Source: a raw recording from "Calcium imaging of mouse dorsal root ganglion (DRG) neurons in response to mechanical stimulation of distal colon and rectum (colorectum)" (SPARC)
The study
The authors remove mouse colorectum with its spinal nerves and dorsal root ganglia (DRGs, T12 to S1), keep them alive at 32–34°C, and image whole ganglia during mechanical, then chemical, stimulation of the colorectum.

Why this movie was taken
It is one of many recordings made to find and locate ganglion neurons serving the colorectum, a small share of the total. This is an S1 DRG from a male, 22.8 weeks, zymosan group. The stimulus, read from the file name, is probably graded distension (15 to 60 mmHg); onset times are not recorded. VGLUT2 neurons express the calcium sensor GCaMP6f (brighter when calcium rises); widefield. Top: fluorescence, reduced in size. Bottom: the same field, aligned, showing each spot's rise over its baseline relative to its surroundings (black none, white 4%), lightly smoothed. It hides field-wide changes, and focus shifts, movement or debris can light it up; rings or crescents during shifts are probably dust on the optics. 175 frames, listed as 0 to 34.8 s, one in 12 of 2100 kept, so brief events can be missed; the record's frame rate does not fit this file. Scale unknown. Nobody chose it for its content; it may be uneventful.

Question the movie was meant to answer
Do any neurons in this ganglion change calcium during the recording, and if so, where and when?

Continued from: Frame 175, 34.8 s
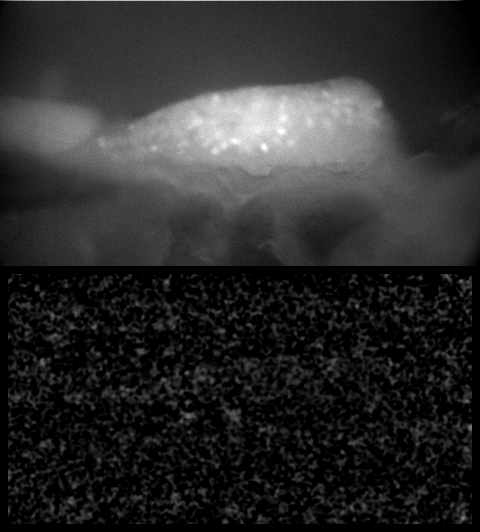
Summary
This S1 ganglion holds the cell bodies of sensory neurons. Spikes arriving from the periphery open calcium channels in the soma, and GCaMP6f should brighten the whole cell, then fade as calcium is cleared.

Most visible neurons stayed quiet while the preparation was displaced four times toward the upper margin, starting near 5.2, 11.8, 18.2 and 24.6 s and released near 10.0, 16.6, 23.0 and 29.6 s. Each lasted about 4.8 s, with about 1.6 s between them, and they grew: about 1.1, 1.7, 2.9 and 4.6 cell widths. No fifth came. Another recording of this ganglion, also labelled distension, shows the same four growing steps; two made during mucosal shear do not. This is best explained by stepped distension pulling on the tissue, though pressure was not recorded.

Two somata gave brief transients: one at the tapered end peaking near 22.0 s, during the third hold, and one near the lower margin at 33.4 s, in almost still tissue. The other patches followed movement and dust.

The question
Largely answered for events of this size. Two neurons change calcium. The tapered-end cell rises between 21.4 and 22.0 s, by about 5%, and is a trace by 22.8 s; a weaker rise of about 2% near 26.6 s is possible. It is spontaneously active: in three other recordings of this ganglion it brightens repeatedly at irregular times, also before the tissue first moves. The cell near the lower margin, about ten cell widths toward the tapered end from the brightest soma, rises from 32.8 s, peaks at about 8% at 33.4 s and is a trace by 34.6 s; it shows no clear event in those other recordings. No group response appears. Dust, displacement and skipped frames leave weak responses possible. Neither cell is shown to serve the colorectum, and few may be in view: elsewhere only 8.3% of 791 lumbosacral colorectal afferents lay in S1 (PMC6513768).

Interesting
1. The displacements are probably a mechanical record of the stimulus. A similar preparation used steps of 15, 30, 45 and 60 mmHg for 5 s each (PMC6513768), which match these in number and, if the listed times hold, duration. High confidence for a distension-linked cause, moderate for the exact pressures. Test: record pressure alongside displacement, and repeat with the colorectum detached.

2. Neither active neuron follows distension. One peaks almost four seconds into the third hold and fires without distension elsewhere; the other rises over three seconds after the last release. Spontaneous transients are seen in lumbar ganglia in a mouse model of inflammatory pain and are silenced by lidocaine on the nerve (PMC11017743), so zymosan could contribute, but this movie has no saline comparison. Moderate confidence for spontaneous firing in the first cell, low for the second. Test: block conduction in the nerve, and count such cells in saline ganglia.

3. Moving the ganglion by almost five cell widths evokes no visible group firing. Its somata keep their spacing and the tissue beneath moves by nearly the same distance, so the cells are probably carried with little strain, while recoil and creep suggest a viscoelastic load path outside the ganglion. Moderate confidence for the movement, low for the absence of firing. Test: move the ganglion without distension while recording from its nerve.

